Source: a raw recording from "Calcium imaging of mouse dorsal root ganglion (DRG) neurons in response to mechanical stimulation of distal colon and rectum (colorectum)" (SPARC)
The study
The authors image mouse dorsal root ganglia (DRGs) still connected to the colorectum ex vivo, to find which neurons respond to mechanical and chemical stimulation of the gut and in which ganglia they lie.

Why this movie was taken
It is one of many recordings covering ganglia from T12 to S1; nobody chose it for what it shows. It films the L2 DRG of a male mouse, 17.2 weeks, saline group (not explained further). VGLUT2 sensory neurons express GCaMP6f (brighter when calcium rises); widefield. The stimulus, read from the file name, is probably graded colorectal distension (steps from 15 to 60 mmHg); onset times are not recorded. Only a small share of a ganglion's neurons serve the colon. Top: fluorescence as deposited, reduced in size. Bottom: the same field, aligned, showing each spot's rise over baseline relative to its surroundings (black none, white 4%), lightly smoothed; changes shared by the whole field are hidden, and focus shifts, movement or debris can light it up. Rings or crescents there when the tissue shifts are probably dust. 175 frames over about 35 s (timing estimated), one in 12 of 2100 kept, so brief events can be missed. Scale not recorded.

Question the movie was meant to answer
Do any neurons in this ganglion change their calcium signal during the recording, and if so where and when?

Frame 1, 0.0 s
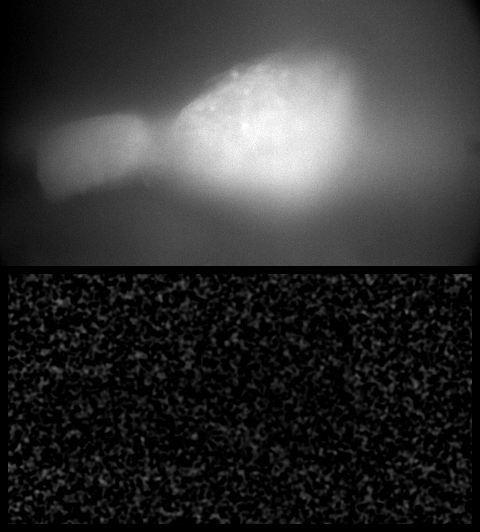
The L2 dorsal root ganglion is at rest as far as this frame can show. It is the bright, swollen body packed with sensory somata. A dimmer, blunt-ended piece of tissue joins it through a narrow neck and is probably a nerve or root stump, though the frame doesn't show which. Each neuron sends one axon branch to the periphery and another toward the spinal cord. Colonic afferents of the lumbar splanchnic nerves have their somata mainly in T10–L1 (PMC6288476), and tracing in male mice found distal-colon neurons mostly in L6, with fewer in S1, L5 and T10–L1 (PMC11263295). L2 therefore probably holds few colorectal neurons, if any. When the gut wall stretches, mechanically gated channels in their endings depolarise the axon, and spikes that invade the soma open voltage-gated calcium channels. GCaMP6f would report this as a fast rise and slower decay confined to one cell body. Probable graded distension therefore asks which somata are recruited, and at what pressure.

The ganglion's glow is mostly resting GCaMP6f fluorescence, summed from in-focus and deeper VGLUT2 neurons plus some autofluorescence. A few bright, soma-like spots near one margin could be neurons with more indicator or higher resting calcium, so brightness alone doesn't make them active. The rise-over-baseline map holds only fine speckle, weaker over the ganglion because brighter tissue has proportionally less photon noise. No neuron stands out as responding yet.

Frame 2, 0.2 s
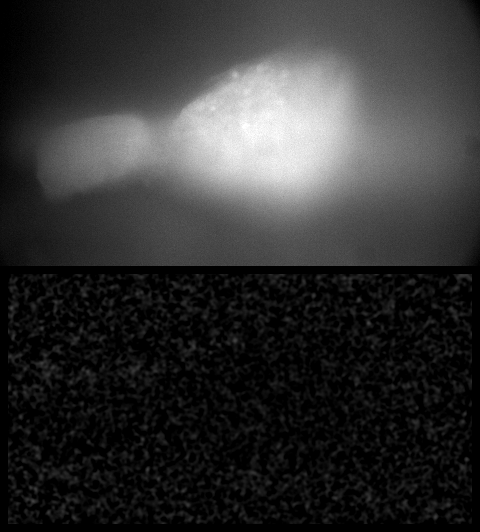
The ganglion's neurons show no clear calcium response over this fifth of a second. The rise-over-baseline map still holds only speckle that rearranges from frame to frame, fainter here because the very first frame is less smoothed. A firing soma should instead brighten as one compact patch and stay bright for several of these frames, because GCaMP6f typically decays over some hundreds of milliseconds, often longer in sensory somata.

Cell bodies along the ganglion's upper margin are as sharp as before in the raw fluorescence, and one of the bright ones coincides with a very faint spot in the map. That is no larger than the surrounding flicker, so I wouldn't call it activity unless it grows or persists. The quiet fits a pre-stimulus baseline, but without onset times it could equally mean that no colon-serving neuron is in focus.

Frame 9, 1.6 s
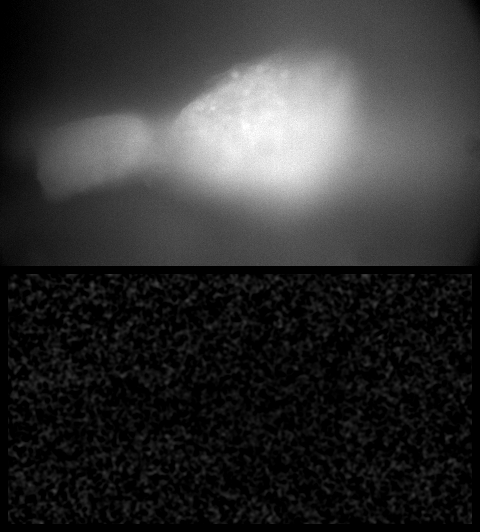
The ganglion's neurons stay quiet through these 1.4 s. No soma brightens and holds its signal, and the rise-over-baseline map still shows only shifting speckle, over the ganglion and the attached stump alike. The very faint spot at the bright soma on the upper margin did not grow or persist, which favours flicker over firing. The bright marginal somata keep the same brightness to within about 1%, fitting steady indicator content or resting calcium.

Silence is a plausible resting state: in other ex vivo recordings, many colorectal afferents fire little or not at all until the gut wall is stretched. If distension has already begun, it has not visibly recruited an in-focus neuron. In a closely related preparation, single spikes usually raised a soma's GCaMP6f signal by more than 3% and the signal took 1–2 s to fall (PMC6513768), so a full-sized response in a superficial soma would probably be noticed. Smaller rises, or cells diluted by out-of-focus glow, could still go unseen.

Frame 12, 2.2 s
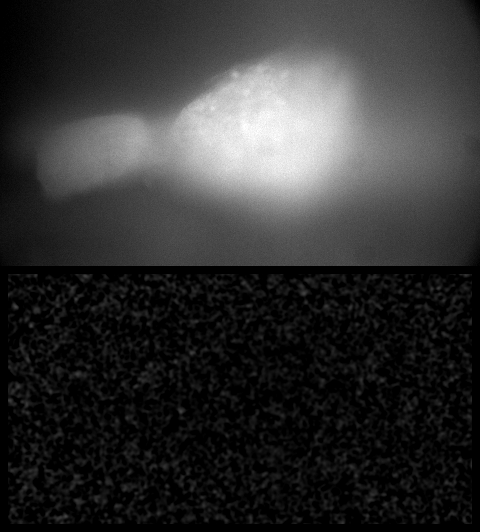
The ganglion's neurons still show no calcium response over these 0.6 s. No soma along the upper margin or in the crowded centre brightens and holds its signal, and the rise-over-baseline map over the ganglion remains fine, shifting speckle. The somata also stay equally sharp, so the tissue holds its focus.

The attached stump has a very faint patch of rise along its upper edge near the neck in the last two frames, barely above the flicker. Axons there could in principle carry a calcium signal, but a slight tissue shift along a bright edge is likelier, and a spike volley should also show up in somata if its fibres belong to in-focus neurons. So about two seconds in, the movie shows no recruitment, whether because distension hasn't begun, is still below threshold, or excites neurons out of focus.

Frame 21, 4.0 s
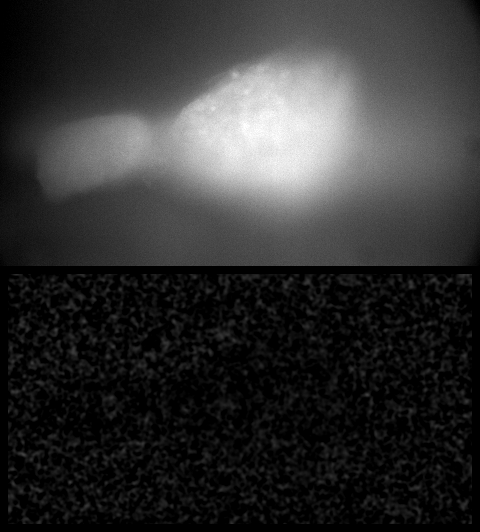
The ganglion's neurons remain without a visible calcium response over these 1.8 s. No soma brightens and holds its signal, and the bright somata along the upper margin keep their resting glow. The faint rise along the stump's upper edge did not build or persist, so it gives no support for a spike volley in the axons there.

At 4.0 s a slightly denser cluster of speckle lies at the upper margin, close to the brightest soma. It is no stronger than flicker elsewhere and sits along a sharp tissue edge, where a tiny shift or focus change could produce it. Only a compact rise lasting into the next frames would suggest that this neuron is firing.

The longer silence makes sustained firing in superficial, in-focus neurons less likely so far. It says less about deep cells or isolated spikes, and it cannot show whether distension has begun.

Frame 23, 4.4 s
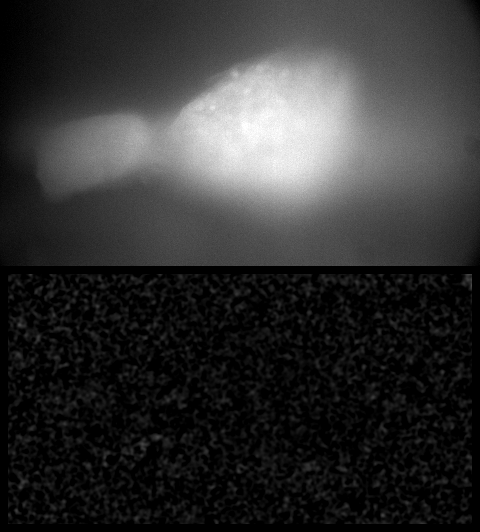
The ganglion's neurons remain without a visible calcium response over these 0.4 s, but at 4.4 s the whole preparation starts to move. Ganglion and stump shift together toward the ganglion's upper margin, by a small fraction of a soma's width. The denser speckle beside the brightest soma on the upper margin did not hold as a compact rise, so that neuron shows no sign of a spike train. A GCaMP6f transient from a train would probably have outlasted this interval.

In the same frame a faint, oblique rise appears along the stump's lower edge near the neck, with a matching loss just beneath it. It follows a tissue boundary rather than the outline of a cell body, and no soma brightens with it. A rise paired with a loss, arriving as the tissue moves, fits displacement much better than calcium entering active axons. For now, the movie still shows no recruited neuron.

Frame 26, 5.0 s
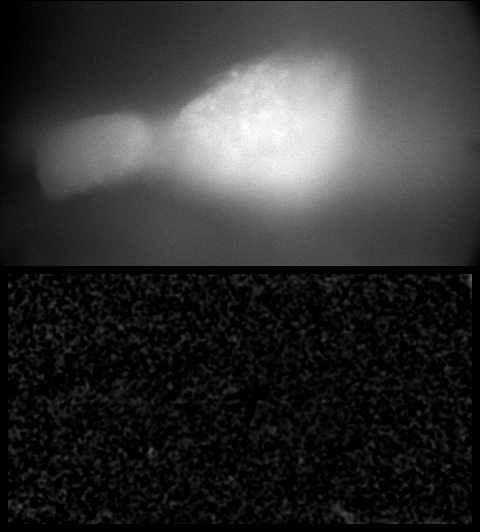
The ganglion's neurons still show no convincing calcium response, while the whole preparation completes an abrupt shift toward the ganglion's upper margin between 4.4 and 4.6 s and stays displaced at 5.0 s. This is probably the gut being loaded by the stimulus device. A second recording of this ganglion under the same probable distension jumps within a frame or two of the same time, and so does one made during fluid flow along the gut lining. The pressure itself isn't recorded, so this timing remains an inference.

The faint rise along the stump's lower edge fades within a frame or two, while a weak band appears near its upper edge at 4.6 s. Tiny crescents over the ganglion and a thin fringe at the field's border appear with the shift, as expected if tissue moves relative to fixed dust. This strengthens the movement reading of the stump's edge signals over calcium entry into its axons. A small bright speck below the neck at 5.0 s lies outside the clearly visible somata. No soma brightens and holds its signal, so if this is the first pressure step, it has recruited no superficial neuron in its first half second.

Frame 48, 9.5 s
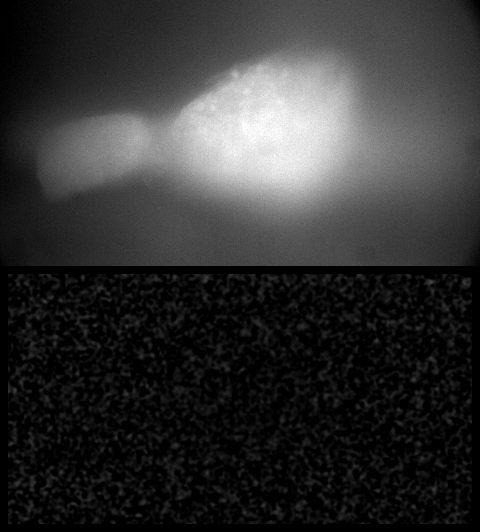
The ganglion's neurons stay without a visible calcium response through these 4.5 s, although the gut is probably distended for nearly all of them. The preparation holds its displaced position until 9.3 s, then swings most of the way back by 9.5 s. The displacement thus lasts about 5 s, as long as each pressure step used in a closely related preparation (PMC6513768). The likeliest reading is one distension step, though the pressure isn't recorded. A second recording of this ganglion returns at almost the same time.

No soma brightens and holds its signal through the step, so it recruits no superficial cell visibly. The somata keep the same sharpness from 5.0 to 9.5 s, so lost focus does not explain the silence. The speck below the neck is gone by 5.8 s, too brief and too far from any clear cell body to suggest a firing neuron. A faint patch that lingers below the ganglion until about 7 s lies outside the tissue and is probably dust displaced by the shift. The stump's upper edge shows one more weak rise at 8.6 s, gone by 9.5 s and without any active soma, so axonal firing remains unsupported.

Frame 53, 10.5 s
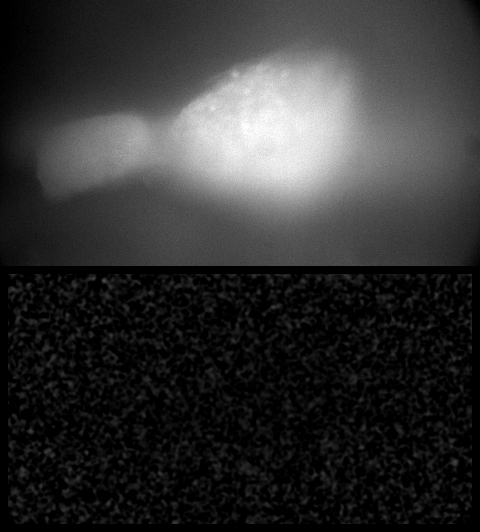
The ganglion's neurons remain without a visible calcium response over this second, which probably falls after a distension step has been released. The preparation rests close to its starting position. No soma brightens and holds its signal, and the rise-over-baseline map carries only speckle that rearranges between frames. The stump's upper edge stays at flicker level too, so its brief earlier rise has not recurred and there is still nothing to suggest axonal firing.

Somata on the upper margin are about as sharp as before, and the brightest one keeps its glow. If the gut was just released, no superficial neuron shows either an off-response or the slow calcium decay that a train during the step would have left. This stretch is therefore quiet, but it tests release rather than stretch. Isolated spikes and deep cells remain untested.

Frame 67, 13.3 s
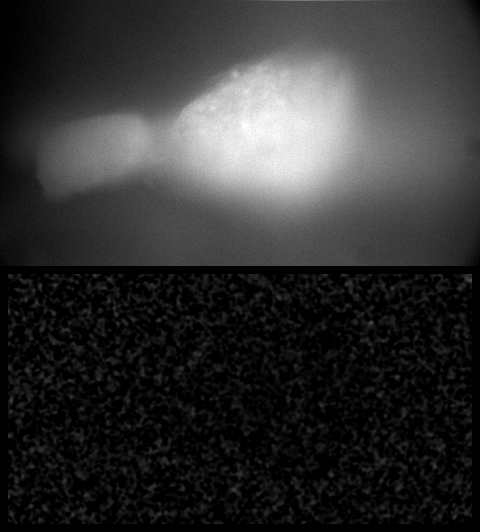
The ganglion's neurons still show no calcium response over these 2.8 s, while the tissue is jolted a second time. At 10.9 to 11.1 s the preparation jumps toward the ganglion's upper margin and settles back by about 11.7 s. A second recording of this ganglion jumps at about the same time, so this is probably the onset of another pressure step rather than chance movement. No soma brightens and holds its signal afterwards, and the brightest soma on the upper margin keeps its resting glow.

A small speck just below the neck at 10.9 s is gone by 11.5 s. It lies near a faint wisp at the tissue edge rather than a recognisable cell body and coincides with the jolt, so movement explains it better than a firing neuron. At 13.3 s a very faint streak follows the ganglion's upper margin near the neck, although the ganglion as a whole is still. It barely exceeds flicker and outlines no soma. If the gut is now held at a higher pressure, no superficial neuron has visibly been recruited.

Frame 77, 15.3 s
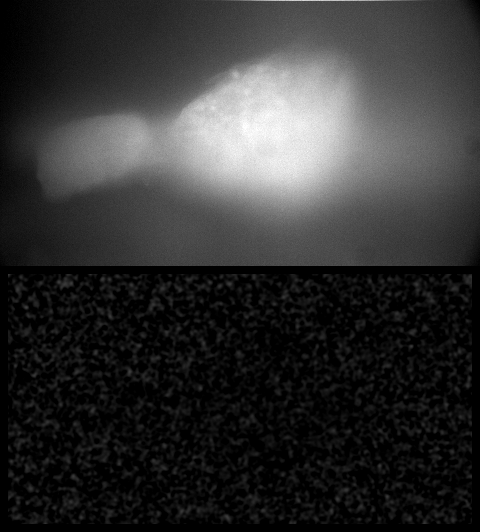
The ganglion's neurons again show no visible calcium response over these 2 s, and the ganglion itself holds still. No soma brightens and holds its signal, and the faint streak along the upper margin at 13.3 s is gone by the next frame, so it gives no evidence of firing in the cells beneath it.

A small speck below the neck shows at 13.7 and 13.9 s, disappears, then returns weakly at 14.9 s. It sits on the faint wisp at the tissue edge, where the speck at 10.9 s also lay. Repeated flickers on this wisp, with no cell body visible there and no shift of the ganglion beside it, suggest a loose shred of connective tissue or nerve sheath swaying in the bath rather than a neuron firing. If the jolt at 11 s began a pressure step, this stretch belongs to it. The quiet tissue then makes it a fair test of the superficial somata, none of which is visibly recruited.

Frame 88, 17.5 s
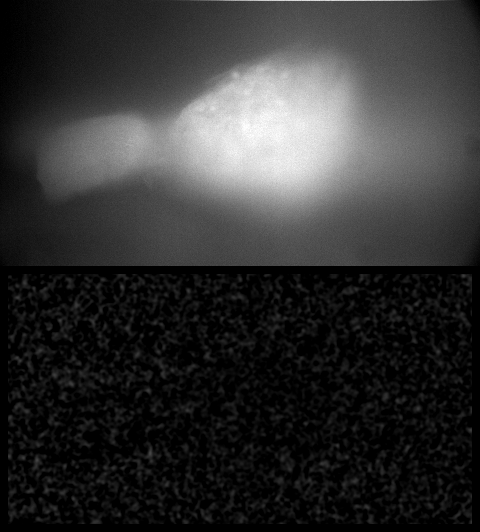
The ganglion's neurons show no visible calcium response over these 2.2 s, although the tissue moves out and back again. From 15.7 s the preparation drifts toward the ganglion's upper margin, and between 17.3 and 17.5 s it snaps back within one frame. A second recording of this ganglion makes the same excursion at the same time. About 5 s separate the jolt at 11 s from the drift, so the drift is probably the gut relaxing after a step and the snap the onset of the next.

Halfway through the recording, no soma that this view can resolve has been recruited. Somata along the upper margin are as sharp at 17.5 s as at 15.3 s, and none has a compact rise over baseline. The wisp below the neck flickers as a small crescent at 15.7 s, just as the drift begins, and is gone by 16.1 s. Its shape and timing suggest a displaced edge rather than a soma filling with calcium. The stump's upper edge brightens very faintly around the snap, again without an active soma, so axonal firing remains unsupported.

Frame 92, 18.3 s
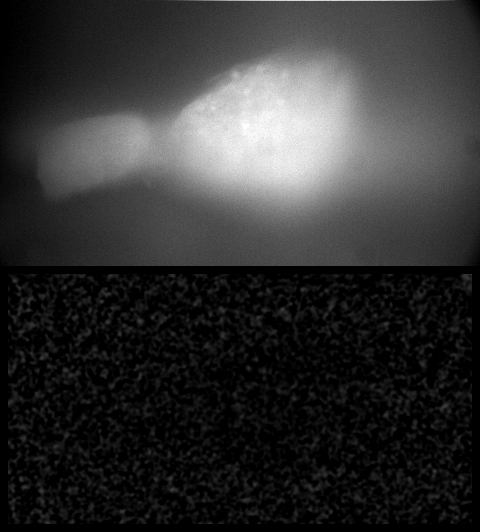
The ganglion's neurons still show no visible calcium response over these 0.8 s, while the tissue settles after its sudden shift at 17.5 s. The somata keep the same sharpness, and the rise-over-baseline map has no compact patch at any of them. If the shift marked a new pressure step, its first second has recruited no superficial cell.

The wisp below the neck changes from a faint streak at 17.5 and 17.7 s to a small crescent at 17.9 and 18.1 s, then disappears from the map by 18.3 s, although a faint wisp remains in the raw fluorescence. A signal that changes shape while its source stays visible fits loose tissue swaying better than a fixed soma filling with calcium. A very faint, diffuse patch along the stump's upper part, strongest near 17.7 s, also fades to flicker level. It accompanies the settling and has no active soma beside it, so it gives no good evidence of axonal firing.

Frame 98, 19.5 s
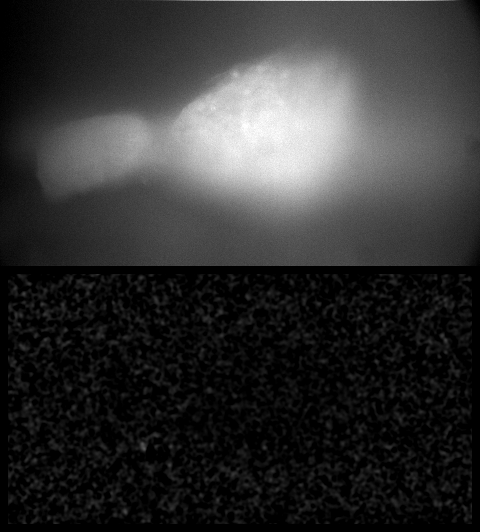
The ganglion's neurons still show no visible calcium response over these 1.2 s. The somata on the upper margin and in the crowded centre keep their resting glow, and none has a compact rise over baseline, so the probable distension has not visibly recruited a superficial cell.

The only change is again at the wisp below the neck, which is quiet until a faint speck appears at 19.3 s and brightens slightly by 19.5 s. A small blank patch, emptier than the surrounding speckle, lies right beside it, and the wisp itself looks fainter and slightly displaced in the raw fluorescence. A rise paired with a neighbouring loss is what loose tissue leaves when it swings from one place to another. A soma filling with calcium would brighten in place, without an adjacent loss. This strengthens the movement reading, though the frames cannot say whether bath flow or a pull from the gut moves it.

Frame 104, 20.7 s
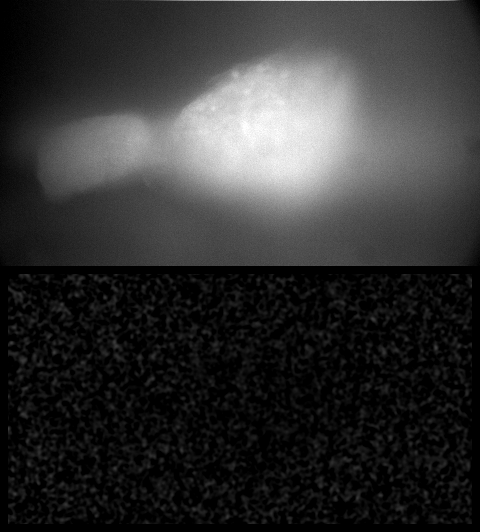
The ganglion's neurons show no visible calcium response over these 1.2 s. Somata along the upper margin and in the crowded centre keep their resting glow, and none has a compact rise over baseline. They look very slightly crisper in the single frame at 20.7 s, which is hardly beyond frame-to-frame noise and reports nothing about calcium.

The speck at the wisp below the neck weakens by 19.7 s and is lost in the flicker from 19.9 s, along with the blank patch beside it. The wisp itself is clearer again in the raw fluorescence at 20.7 s. Rise and neighbouring loss vanishing together while the structure stays visible fits loose tissue swinging back to its usual place, rather than a cell clearing calcium.

The stump stays at flicker level too, and the ganglion holds still. If the shift at 17.5 s began a pressure step, this quiet stretch lies within it and argues against a sustained train in a superficial neuron. It says little about deep cells or small single-spike rises.

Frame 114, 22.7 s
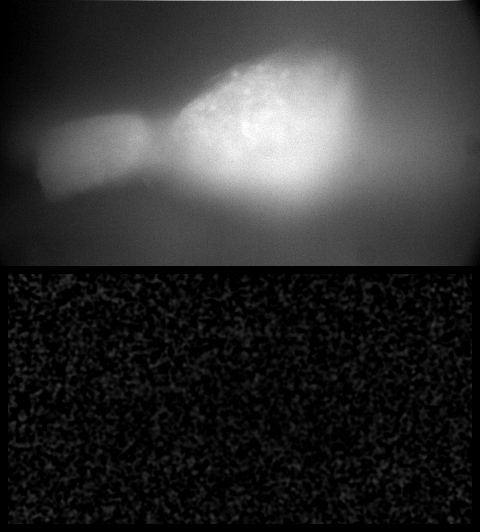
The ganglion's neurons show no convincing calcium response over these 2 s, and in the last two frames the tissue moves again. At 22.5 and 22.7 s the preparation slides toward the ganglion's upper margin, 5 s after the shift at 17.5 s. A second recording of this ganglion moves at the same time, so this is probably a pressure step being released. If so, the whole step has passed without visibly recruiting a superficial neuron.

The nearest thing to a signal is a very faint streak along the upper margin beside the neck at 21.1 and 21.3 s, which is gone by 21.7 s. It lies where a streak appeared at 13.3 s, follows the tissue edge rather than one soma's outline, and barely exceeds the flicker. The ganglion as a whole is steady then, so a small local displacement of that edge is only a guess. A brief weak transient in a marginal cell can't be excluded. The wisp below the neck lights as a small speck at 22.1 s and is lost again by 22.3 s, consistent with the earlier swaying. The bright somata on the upper margin keep their resting glow.

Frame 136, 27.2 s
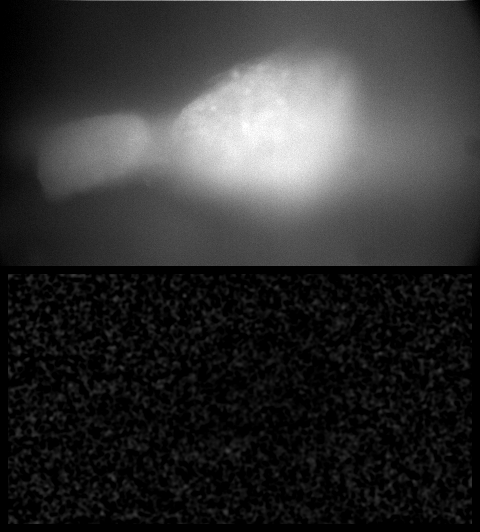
The ganglion's neurons still show no visible calcium response over these 4.5 s, through what is probably the start of a fourth pressure step. The preparation stays displaced until 23.9 s and snaps back by 24.1 s, about 6.6 s after the snap at 17.5 s; a second recording of this ganglion snaps at the same time. If the pressures rise in order, this would be the highest. From then to 27.2 s no soma brightens and holds its signal, and the somata are no crisper or softer than before.

A very faint streak follows the upper margin near the neck at 23.5 s and is gone by 24.1 s. This is about where streaks appeared at 13.3 and 21.1 s, and here it comes and goes with the displacement. A margin shifting beneath a fixed view explains it better than a neuron firing in bursts, since no soma takes shape. A weak speck on the blurred lower margin at 27.2 s barely exceeds flicker and would need to persist to count.

The wisp below the neck shows only a weak flicker near 24.5 s. So even this probable step has not visibly recruited a superficial neuron.

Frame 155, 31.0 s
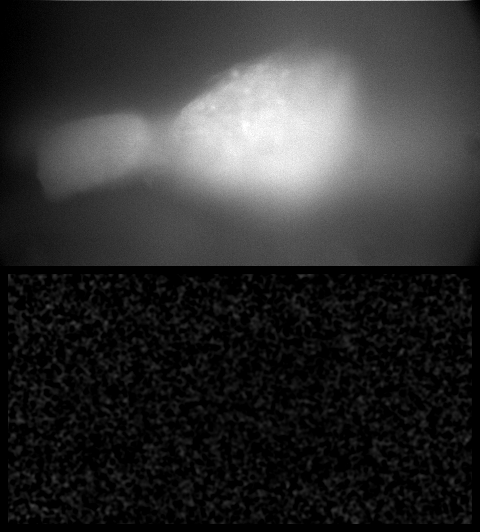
The ganglion's neurons still show no visible calcium response over these 3.8 s, while the tissue shifts once more. At 29.2 s the preparation jumps toward the ganglion's upper margin and stays there to 31.0 s. The jump comes 5 s after the snap at 24.1 s and recurs at the same time in a second recording of this ganglion, so it probably marks the release of a pressure step. That step has then passed without visibly recruiting a superficial soma.

The weak speck on the blurred lower margin at 27.2 s is gone by 27.8 s, so it gives no support for a deeper neuron firing there. The somata are as sharp at 31.0 s as at 27.2 s, and the brightest marginal ones keep their glow. The wisp below the neck lights very faintly at 29.0 s, just before the jump, and is lost by 29.8 s.

If four pressure steps have now been given, the likeliest reason for the silence is that few or none of the in-focus cells serve the colon. Responses in deep cells, or small single-spike rises, could still be hidden.

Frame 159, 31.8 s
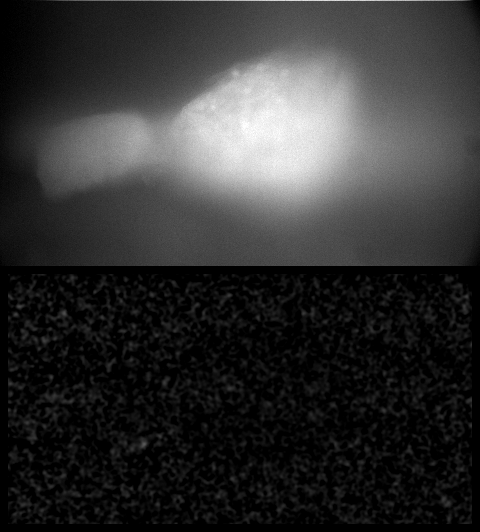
The ganglion's neurons still show no visible calcium response over these 0.8 s. Somata on the upper margin and in the crowded centre keep their resting glow, and none has a compact rise over baseline. If the shift at 29.2 s marked the release of a pressure step, no delayed recruitment follows it.

The main local change comes at 31.8 s, when a faint, slightly elongated rise appears at the wisp below the neck, stretching along the stump's lower edge. The ganglion has edged a little further toward its upper margin, and the stump has moved slightly more in the same direction, so it has probably swung relative to the ganglion and carried the wisp along. A very faint band near the stump's upper edge belongs to the same movement, because that edge gains signal while the lower edge loses it. Active axons seem less likely, because the rise follows a tissue edge and no soma brightens with it. Its appearance in a single frame leaves its duration untested.

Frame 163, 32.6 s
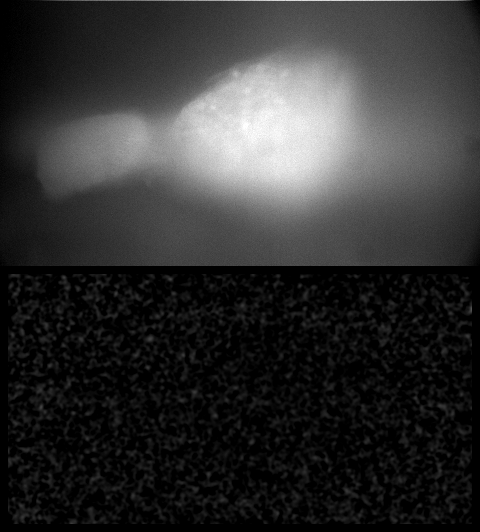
The ganglion's neurons still show no visible calcium response over these 0.8 s, while the stump and its wisp probably complete one swing and return. The rise below the neck strengthens at 32.0 s into a short oblique streak reaching toward the neck. It weakens at 32.2 s with a small blank patch just beneath it, and is lost in the flicker by 32.4 s. In the raw fluorescence, the blurred wisp of 31.8 s is again a small distinct tag at 32.6 s.

A course of roughly half a second could by itself suit a GCaMP6f transient. However, the streak follows the tissue edge and has a neighbouring loss, as at 19.5 s, and resembles the streak at 4.4 s, when the whole preparation moved. Displacement explains this better than calcium in axons. Somata on the upper margin keep both their sharpness and their glow, so no cell joins in. What drives this swing remains unknown: it comes well after the last large shift of the ganglion, which favours bath flow a little over a pull from the gut.

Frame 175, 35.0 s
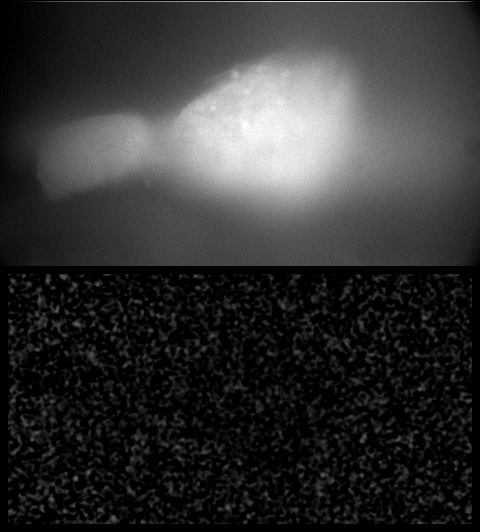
The ganglion's neurons end the recording as they began it, with no visible calcium response over these last 2.4 s. No soma brightens and holds its signal, and the stump and the wisp below the neck stay at flicker level, so the swing at 32 s has not recurred. The tissue stays slightly displaced toward the ganglion's upper margin rather than returning to its starting position. The speckle is stronger at 35.0 s, but it rises over tissue and empty bath alike. That is probably weaker smoothing at the last frame rather than calcium entry.

Across the 35 s, then, no in-focus neuron shows a convincing response, and the only local changes fit moving tissue edges. The tissue moved in a pattern that fits four 5 s pressure steps between about 4.4 and 29 s, so distension probably did occur. The simplest guess is that few or none of these superficial L2 cells serve the colon; tracing in male mice places most distal-colon neurons in L6, with fewer in S1, L5 and T10–L1 (PMC11263295). The movie cannot exclude deep responders, small single-spike rises, or cells firing steadily throughout, whose calcium would be counted as baseline. It therefore doesn't show that this ganglion lacks colorectal afferents.

